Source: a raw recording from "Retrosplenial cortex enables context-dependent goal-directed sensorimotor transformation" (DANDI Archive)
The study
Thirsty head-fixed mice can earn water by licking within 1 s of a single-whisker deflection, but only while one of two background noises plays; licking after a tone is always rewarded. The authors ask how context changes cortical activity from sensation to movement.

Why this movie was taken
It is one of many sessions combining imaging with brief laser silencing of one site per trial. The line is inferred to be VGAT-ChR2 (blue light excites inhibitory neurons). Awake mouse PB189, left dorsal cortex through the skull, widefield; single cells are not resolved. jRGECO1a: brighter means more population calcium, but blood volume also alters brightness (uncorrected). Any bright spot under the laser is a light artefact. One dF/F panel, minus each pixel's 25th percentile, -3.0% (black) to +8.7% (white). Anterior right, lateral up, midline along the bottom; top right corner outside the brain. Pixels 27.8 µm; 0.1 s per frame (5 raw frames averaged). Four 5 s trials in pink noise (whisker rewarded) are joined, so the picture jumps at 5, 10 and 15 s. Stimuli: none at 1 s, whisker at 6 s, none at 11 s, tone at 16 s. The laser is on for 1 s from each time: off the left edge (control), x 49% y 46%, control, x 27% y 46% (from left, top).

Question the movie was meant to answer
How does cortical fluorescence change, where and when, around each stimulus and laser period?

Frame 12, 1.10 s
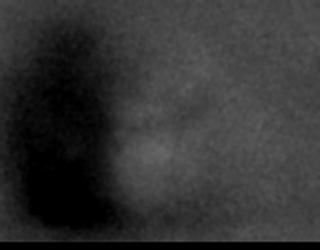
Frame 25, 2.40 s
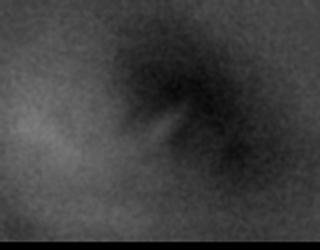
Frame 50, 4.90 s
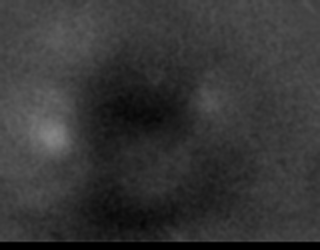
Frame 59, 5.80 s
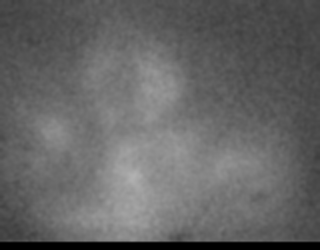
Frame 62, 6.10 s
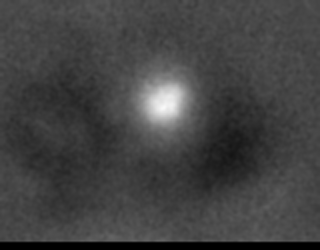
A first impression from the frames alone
The off-cortex control light appears to silence posterior cortex. In both control-light seconds (frames 11-21 and 111-121) posterior cortex is low on average, reaching about -3%, and most of it recovers within about 0.2 s of light-off. Each light second averages below zero in these areas, and no unlit second does. The fall is too fast for blood volume, and leaked light would brighten cortex. Stray blue light driving inhibitory neurons, with lost local excitation helping, is the likeliest reading. If so, trials compared with this control would underestimate posterior effects. Unlit cortex elsewhere also reaches -3% (14.9 s), so timing and location carry the argument, not depth.

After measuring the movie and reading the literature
"Off-brain" control light quiets auditory cortex
In 7 of 8 trials from two mice, aiming the blue laser just off the cortex as a supposedly neutral control was accompanied by darkening at auditory cortex that ended within about 0.1-0.3 s of the light going off, so this control was probably not neutral there.

Three tests that would settle the cause could not be run: an opsin-negative jRGECO1a mouse with this beam position, a shielded beam, and laser-off trials in the same sessions. What follows shows an effect tied to light and place in two mice; its mechanism is inferred. 

In about half the trials the beam is aimed just behind the imaged cortex, as a control. In the main movie both control seconds darken posterior cortex. Auditory cortex falls from about +0.6% to -1.9%, and from +0.8% to -0.9%, within 0.1-0.2 s of light-on, and is above zero 0.1 s after light-off. 

With the spot's position taken from the other mouse, 7 of 8 ChR2 control trials show a fall, the exception being a tone trial with licking. Relative to the whole-cortex mean all 8 fall by 1.09-2.09, against +0.22 to -1.01 in 8 trials with the beam elsewhere; the gap is small and lick-driven brightening inflates it. In 7 of 8 the spot's steepest rise is at light-off. In 5 of 8 the deepest point lies beside mapped auditory cortex, against 0 of 8 with the beam elsewhere. tdTomato shows no fall in 2 of 2. 

Several measurements go against the first reading. The light-off rise also appears in 4 of 8 other laser trials, including an anterior one. Laser-free cortex reaches -1.31, so only 4 of 8 falls clearly exceed it by size alone. Unlit posterior cortex averages below zero in the sibling session. The visual part barely repeats in the second mouse, and one visual decline precedes the light. In the main movie the deepest point is posterior, not auditory. 

Blue light reaching inhibitory neurons remains the best explanation (about 75%). Direct scatter with network spread fits the main movie and published spread and rebound. Light on midbrain behind cortex fits the second mouse better, where auditory cortex falls more than the posterior edge in 4 of 4, but not the main movie. Arousal can hyperpolarise auditory cortex, and a response to seeing or hearing the laser is not excluded. 

Percentile subtraction and joining cannot create timed falls; averaging blurs edges by 0.1 s; selection of excerpts could inflate consistency. 

The paper treats these trials as reference for lick maps and its imaging projection, and describes its opsin-negative imaging control for wS1 and wM1/2 only. I found no report of the effect. Underestimation of auditory or posterior effects is possible but untested. The nearest opened paper, PMC6892606, shows spread from beams on cortex; an off-cortex control doing this is what remains new.

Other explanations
1. Spontaneous, arousal or movement-related fluctuation, about 10%. For: auditory cortex falls to -1.31 without laser; all 4 PB187 control trials include licking; arousal depolarises then hyperpolarises auditory cortex (PMC5883328); the whole-cortex-subtracted value is also -1.01 in a lick trial with the beam at (94,46). Against: light-locked recovery in 7 of 8 control trials, and 3 of 3 without stimulus or licks.
2. Generic sensory effect of the laser (seen light, mirror noise), about 13%. For: light-off rises also in 4 of 8 trials with other beams; a gradual -1.01 at (49,46); superior colliculus-pulvinar input can suppress auditory cortex (PMC7080503); no opsin-negative test. Against: raw held-out spot -0.01 with beam at (72,31), -0.49 at (61,46), +2.24 at (94,46), although stimulus and licking differ; visible light would be expected to brighten visual cortex.
3. Blood volume, bleaching, shutter or optics, about 2%. For: signal uncorrected. Against: speed (0.1-0.3 s), focal map, 0 of 2 tdTomato trials.
4. Splicing or display: joins are at 5, 10, 15 s, not at the light edges; clipping only hides depth.

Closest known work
NEAREST OPENED: PMC6892606 (passages; Li et al. 2019). Same: VGAT-ChR2 silencing spreads beyond the light, inhibitory neurons are driven to 1.5 mm, rebound follows offset. Different: the beam was on cortex. Left as new: the effect arises from a beam used as an off-cortex control, with auditory cortex as its most repeatable place. 
PMC11543908 (opened, passages): laser light in opsin-free mice activates visual cortex through the retina; same off-target theme, opposite sign. 
PMC7080503 (opened, passages): pulvinar driven by superior colliculus suppresses auditory cortex; possible route, no stray control light. 
PMC5883328 (opened, passages): arousal hyperpolarises auditory cortex; relevant rival. 
PMC7814476 and PMC8897194: seen in search only. 
No paper found measuring cortical silencing by an 'outside the brain' control beam, in 9 title-and-abstract searches, which is weak evidence of absence.

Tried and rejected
Simple distance-from-beam law: PB187 is centred on auditory cortex but the main movie is deepest more posteriorly, so no single spatial rule fits. Light-off rise as a control-specific sign: rejected, because 4 of 8 other ChR2 laser trials share it. Fall size alone: rejected, because laser-free cortex reaches similar values. Nearby silencing at (16,60) also lowers the spot (-1.87). No-laser and tdTomato movies searched: no matching event at trial times or under light. 

Processing: subtracting each pixel's 25th percentile is a constant and cannot create a timed fall; 5-frame averaging smears edges by about 0.1 s; clipping hides depth. Excerpting could matter: 8 control trials were seen out of many, chosen by others, and the auditory spot was first noticed in these data, so I tested it with locations taken from the other mouse. Effects on behaviour could not be tested.

